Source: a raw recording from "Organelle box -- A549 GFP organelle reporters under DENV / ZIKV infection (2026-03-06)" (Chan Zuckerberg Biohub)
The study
Live A549 human lung adenocarcinoma cells, each well carrying one GFP-tagged organelle marker, were imaged every 6 h under dengue infection, Zika infection or no infection (two control wells). It is a general imaging collection; nobody chose this field for what it shows, and it may be uneventful.

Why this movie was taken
It is one of 9 fields from the dengue well C4 with this marker; fields may overlap and are not independent replicates. Left panel: GFP-tagged ATG101, a marker for autophagosome formation sites, as a maximum projection that may not span the cells' whole depth, shown with gamma 0.7; the brightest parts can saturate. Right panel: label-free phase of the same field, one plane. Spinning-disk confocal, 0.353 µm per pixel. There are only 4 frames, at 0, 6, 12 and 18 h after the first; filming began a few hours after virus was added, dose not given. No channel reports which cells are infected. Cells can move, divide or detach unseen between frames. Bleaching, drift and focus were not corrected.

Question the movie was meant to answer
In a well given dengue virus, do the ATG101 signal and the cells' number, shape or appearance change over 18 h, and if so how?

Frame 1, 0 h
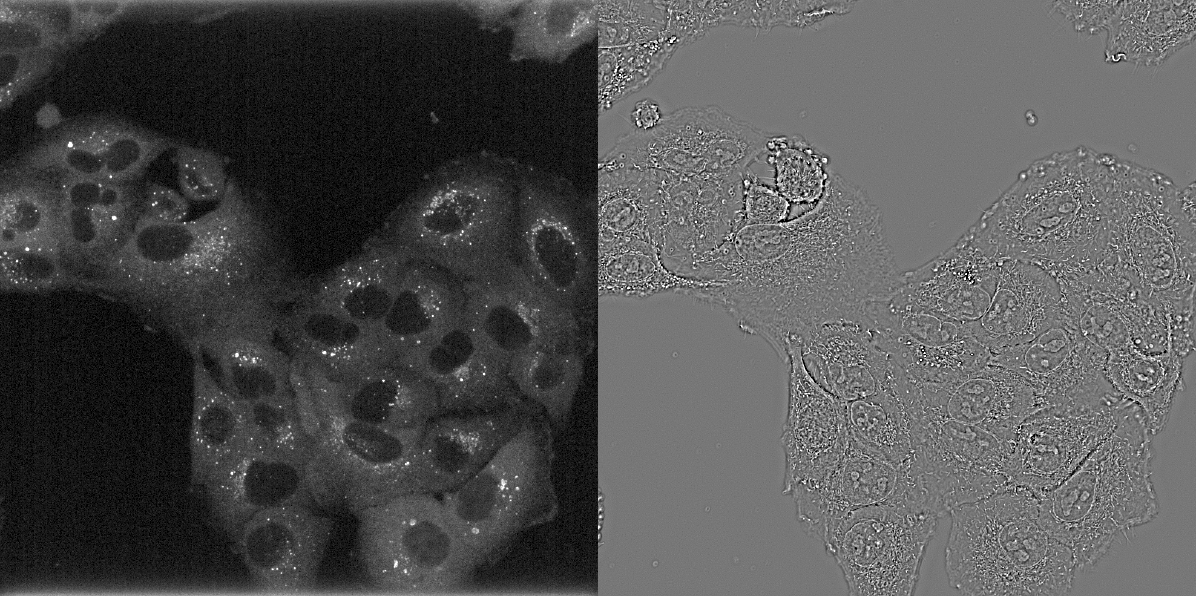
These A549 lung carcinoma cells are running what looks like ordinary, low-level autophagy, with no obvious sign of infection damage yet. ATG101 pairs with ATG13 in the ULK1 complex, which also contains FIP200. In other cells, this complex is mostly dispersed in the cytosol and gathers briefly on ER-associated sites when starvation or stress calls for a new autophagosome. That fits the diffuse ATG101 signal here, which is weak in the nuclei, with scattered puncta often concentrated on one side of the nucleus. Some puncta may instead be tagged-protein aggregates or autofluorescent lysosomes, and a snapshot cannot measure autophagic flux.

The cells differ already: one very broad cell holds a dense cloud of fine puncta beside its large nucleus, while neighbours carry fewer, larger ones. Most cells lie flat in cohesive islands with open space to spread into. Two compact, phase-dense cells sit side by side on the upper island, one with a blebbed rim. Both keep an intact-looking, ATG101-positive cytosol with puncta, so they are more likely recent daughters or loosely attached cells than dying ones. One neighbour appears to have several nuclei or a lobed one, a common abnormality in cancer lines.

Dengue replicates on remodelled ER membranes and is known to engage autophagy, so infection could alter these puncta. Only hours after virus addition, and with no infection reporter, this frame is a baseline rather than proof of an uninfected state.

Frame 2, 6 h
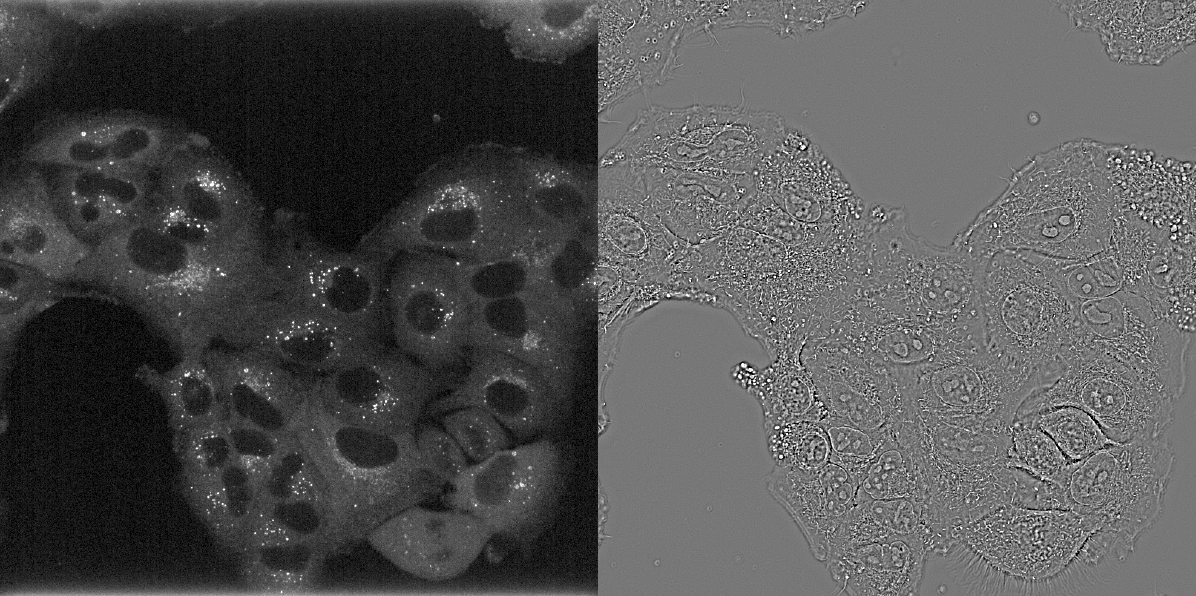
The cells are moving and dividing, with no clear shift in autophagy across the field. The lower right-hand cell has pulled in, leaving retraction fibres, and was probably caught in mitosis. Its single nuclear void has gone, and two small ATG101-poor patches about 11 µm apart remain in an otherwise even cytosol, as expected if separating chromosome masses exclude the protein after nuclear envelope breakdown. Its large puncta are gone, leaving a few small ones. In other cells CDK1 represses autophagosome initiation during mitosis, and it resumes after division (PMC7138195). No DNA marker confirms the stage, and its roughly one-quarter brighter diffuse signal may simply reflect a thicker cell.

The lower cluster holds more, smaller nuclei, and a hand count for the field rises from about 27 to 33. Further divisions would explain this, though migration may contribute. Two small, compact cells wedged into the right side of the lower island may also be recent daughters.

Other cells keep ATG101 in the cytosol, with puncta beside the nuclei. The broad cell keeps its dense cloud and several neighbours show crisper puncta, but punctum density over the cell area is unchanged, near 20 per 1,000 µm².

The two compact cells on the upper island are gone; flat cells with bright punctum clusters beside their nuclei occupy their place, so the pair probably respread. Blebs or vesicles stud cells at both outer edges of the right-hand island, hinting at stress or retraction but not identifying infection.

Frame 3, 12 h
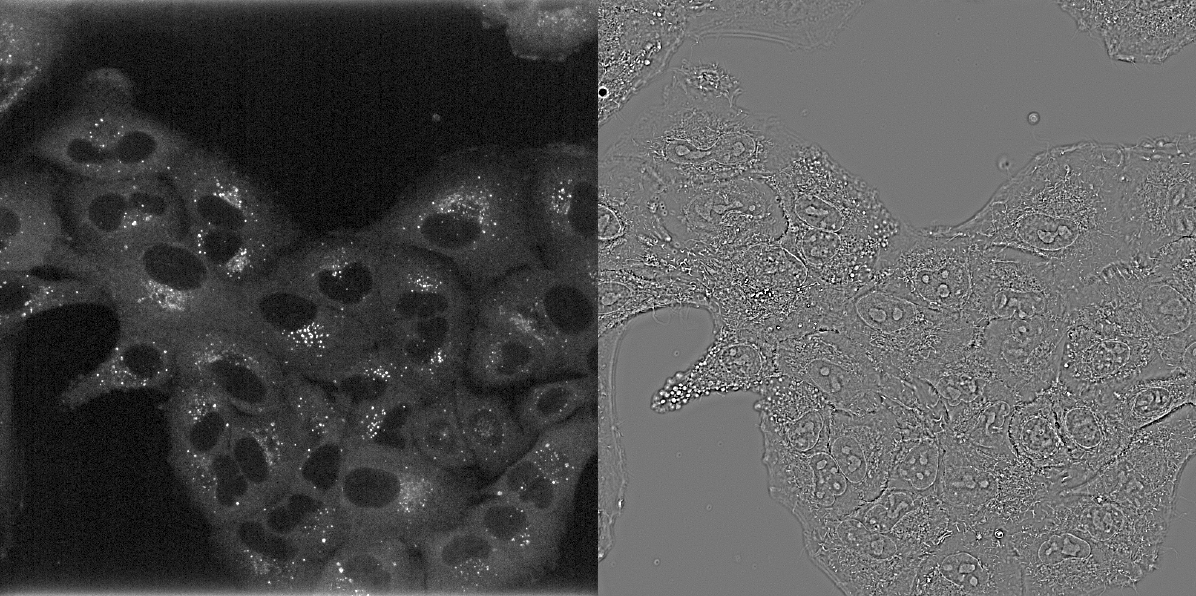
The cells are still spreading and rearranging into a more continuous sheet, with no field-wide loss or rounding that would suggest infection damage. Cell cover has grown from about 61% of the field at the start to 72%. Two flat cells, their nuclei about 20 µm apart, now lie where the pulled-in cell was. They share its relatively bright cytosol and faint nuclear contrast and have regained clusters of puncta. They are probably its daughters, which supports a division there and fits known resumption of autophagosome initiation afterwards. The two compact cells, if they are the same pair, have flattened and remain poor in puncta, so daughters do not all look alike.

ATG101 is still mainly cytosolic, but puncta form tight clusters beside several nuclei, and the broad cell's once diffuse cloud has drawn into a compact patch against its nucleus. Microtubule-based transport toward the cell centre probably gathers these structures. Punctum density across the field has not changed, so this is redistribution rather than a measured rise. In live imaging of other cells, puncta of ATG101's partner ATG13 last only about 3 minutes (PMC7138195). Clusters present at successive time points therefore imply repeated formation, or longer-lived aggregates or lysosomes; they do not show increased flux.

The blebbed cell at the left edge, probably the same one, is now drawn out into the gap with vesicles at its tip. It remains attached, so stress or a retracting tail is likelier than completed death.

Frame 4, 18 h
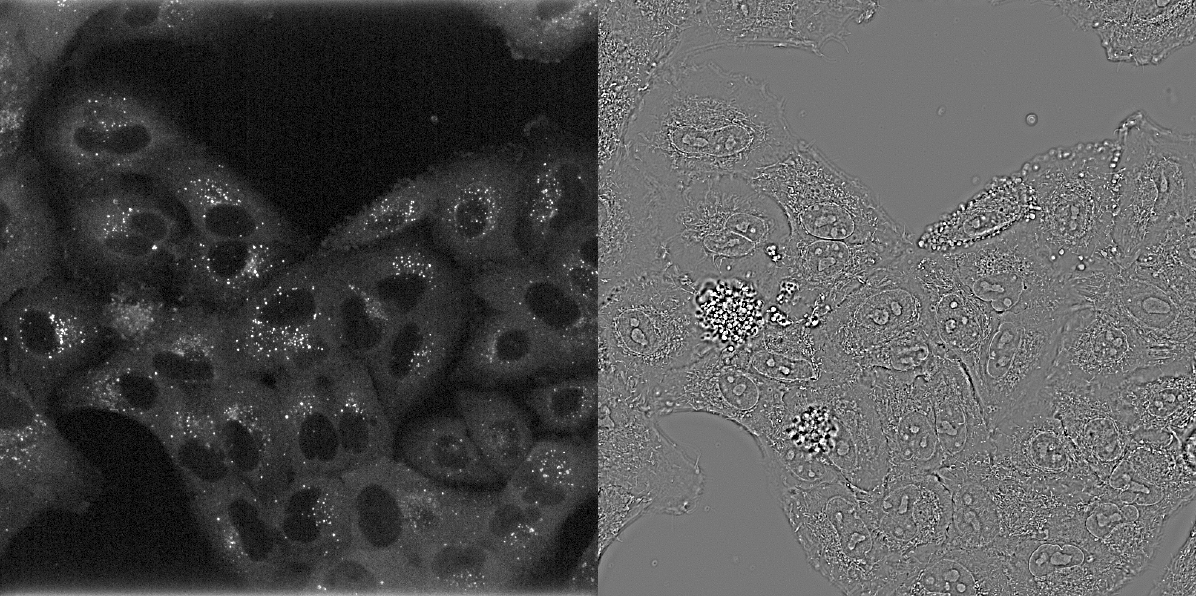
At least one cell, and perhaps two, now looks as if it is dying, the clearest damage so far, while most of the sheet stays flat and attached. Two rounded, densely blebbed bodies, about 26 and 20 µm across, sit on the left-hand cells, the larger with fragments beside it. Lobed fragmentation suits apoptosis better than mitotic rounding, though no death marker confirms it and the bodies could have drifted in. The larger body overlies hazy ATG101 signal without a clear nuclear void. The broad, large-nucleus cell lay close by at 12 h; its nucleus is no longer found, whereas plausible matches remain for the nuclei around it, and only a thin, dim layer of cytoplasm lies beside the body. Death of that cell is the simplest reading. The smaller body adds no ATG101 signal of its own, so its origin is unclear.

The vesiculated left-edge extension is gone and a smooth-edged, punctate cell occupies its place, favouring tail retraction. Another narrow cell bordering the upper gap now has vesicles, so edge blebbing may be transient.

ATG101 remains cytosolic, with puncta beside most nuclei. One tight central cluster has probably dispersed around its nucleus. Punctum density is modestly higher, about 23 per 1,000 µm² against 20 before, while the diffuse signal is dimmer, perhaps because cells have thinned. An uninfected field of this collection shows a similar or larger rise in puncta, and another has a blebbed body and a vesicle-studded edge cell. Dengue could contribute to this death, but nothing here shows it.

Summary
These A549 cells kept most ATG101 dispersed in the cytosol, with puncta often gathered beside the nuclei. This fits known ULK1-complex biology, in which ATG101 and ATG13 assemble briefly where autophagosomes begin, though aggregates or autofluorescent lysosomes could also form puncta. At 0 h the cells lay in flat islands, already differing widely in punctum number and size. By 6 h the lower cluster held more, smaller nuclei, one cell had pulled in and was probably in mitosis, with few puncta, and two compact cells on the upper island had respread. By 12 h two probable daughters lay where the mitotic cell had been, the sheet was more continuous, and several cells had tight perinuclear clusters, probably gathered by microtubule transport. At 18 h two rounded, densely blebbed bodies suggested apoptosis, probably including the broad cell with the dense ATG101 cloud, among cells that otherwise stayed flat and attached. Edge vesicles appeared and vanished in different cells, more like membrane retraction or passing stress than committed death.

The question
The movie answers this partly. ATG101 distribution changed in individual cells, with tighter clusters at 6 and 12 h. Punctum density stayed near 20 per 1,000 µm² until 12 h and reached about 23 at 18 h, while diffuse signal fell by about a fifth. Uninfected fields ranged from about 13 to 24 and one rose as much, so this is not a dengue signature. By hand count, nuclei went from about 27 to 33 at 6 h and then about 35; cell cover rose from 61% to 76%. Division, spreading and migration across the field edge can all contribute. Most cells stayed flat, and the clearest damage is the two blebbed bodies at 18 h, but an uninfected field also has such a body. Nothing here can be assigned to dengue: infected cells are unmarked and early infection preceded filming. Eighteen hours may also be too short: in other work on infected A549 cells, autophagosome marker LC3-II rose at 12–24 h and caspase-3 cleavage appeared at 48 h (PMC7766445), and morphology looked normal at 28 h (PMC3966871).

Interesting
1. A pair of compact cells, probably the same at 6, 12 and 18 h, stays poor in puncta, whereas the upper-island pair, compact at 0 h, seems punctum-rich by 6 h and the probable daughters of the 6 h mitosis are punctate by 12 h. Recent division alone may not explain the difference; low initiation or low expression of the tagged protein might. The identities are moderately sure, sisterhood of the compact pairs a guess. Imaging every 10 minutes through division, with LC3 and a starvation challenge, would test it.

2. An upper-island cell appears to keep two closely apposed nuclei, or one bilobed nucleus, in all four frames, suggesting lasting binucleation from failed cytokinesis or fusion. I am fairly sure of the nuclear shape, less of a shared cytoplasm. Uninfected fields also show closely paired or clustered nuclei, so this is more likely a feature of the line than of infection. Membrane and DNA dyes would settle it.

3. The broad, large-nucleus cell with the dense ATG101 cloud is missing at 18 h, when a blebbed body with hazy ATG101 signal lies nearby and neighbouring nuclei have plausible matches. The cell probably died. Confidence is moderate, because 6 h gaps leave room for movement and for debris that settled there. Frequent imaging with a caspase reporter, then staining for dengue antigen, would test its fate and any link to infection.

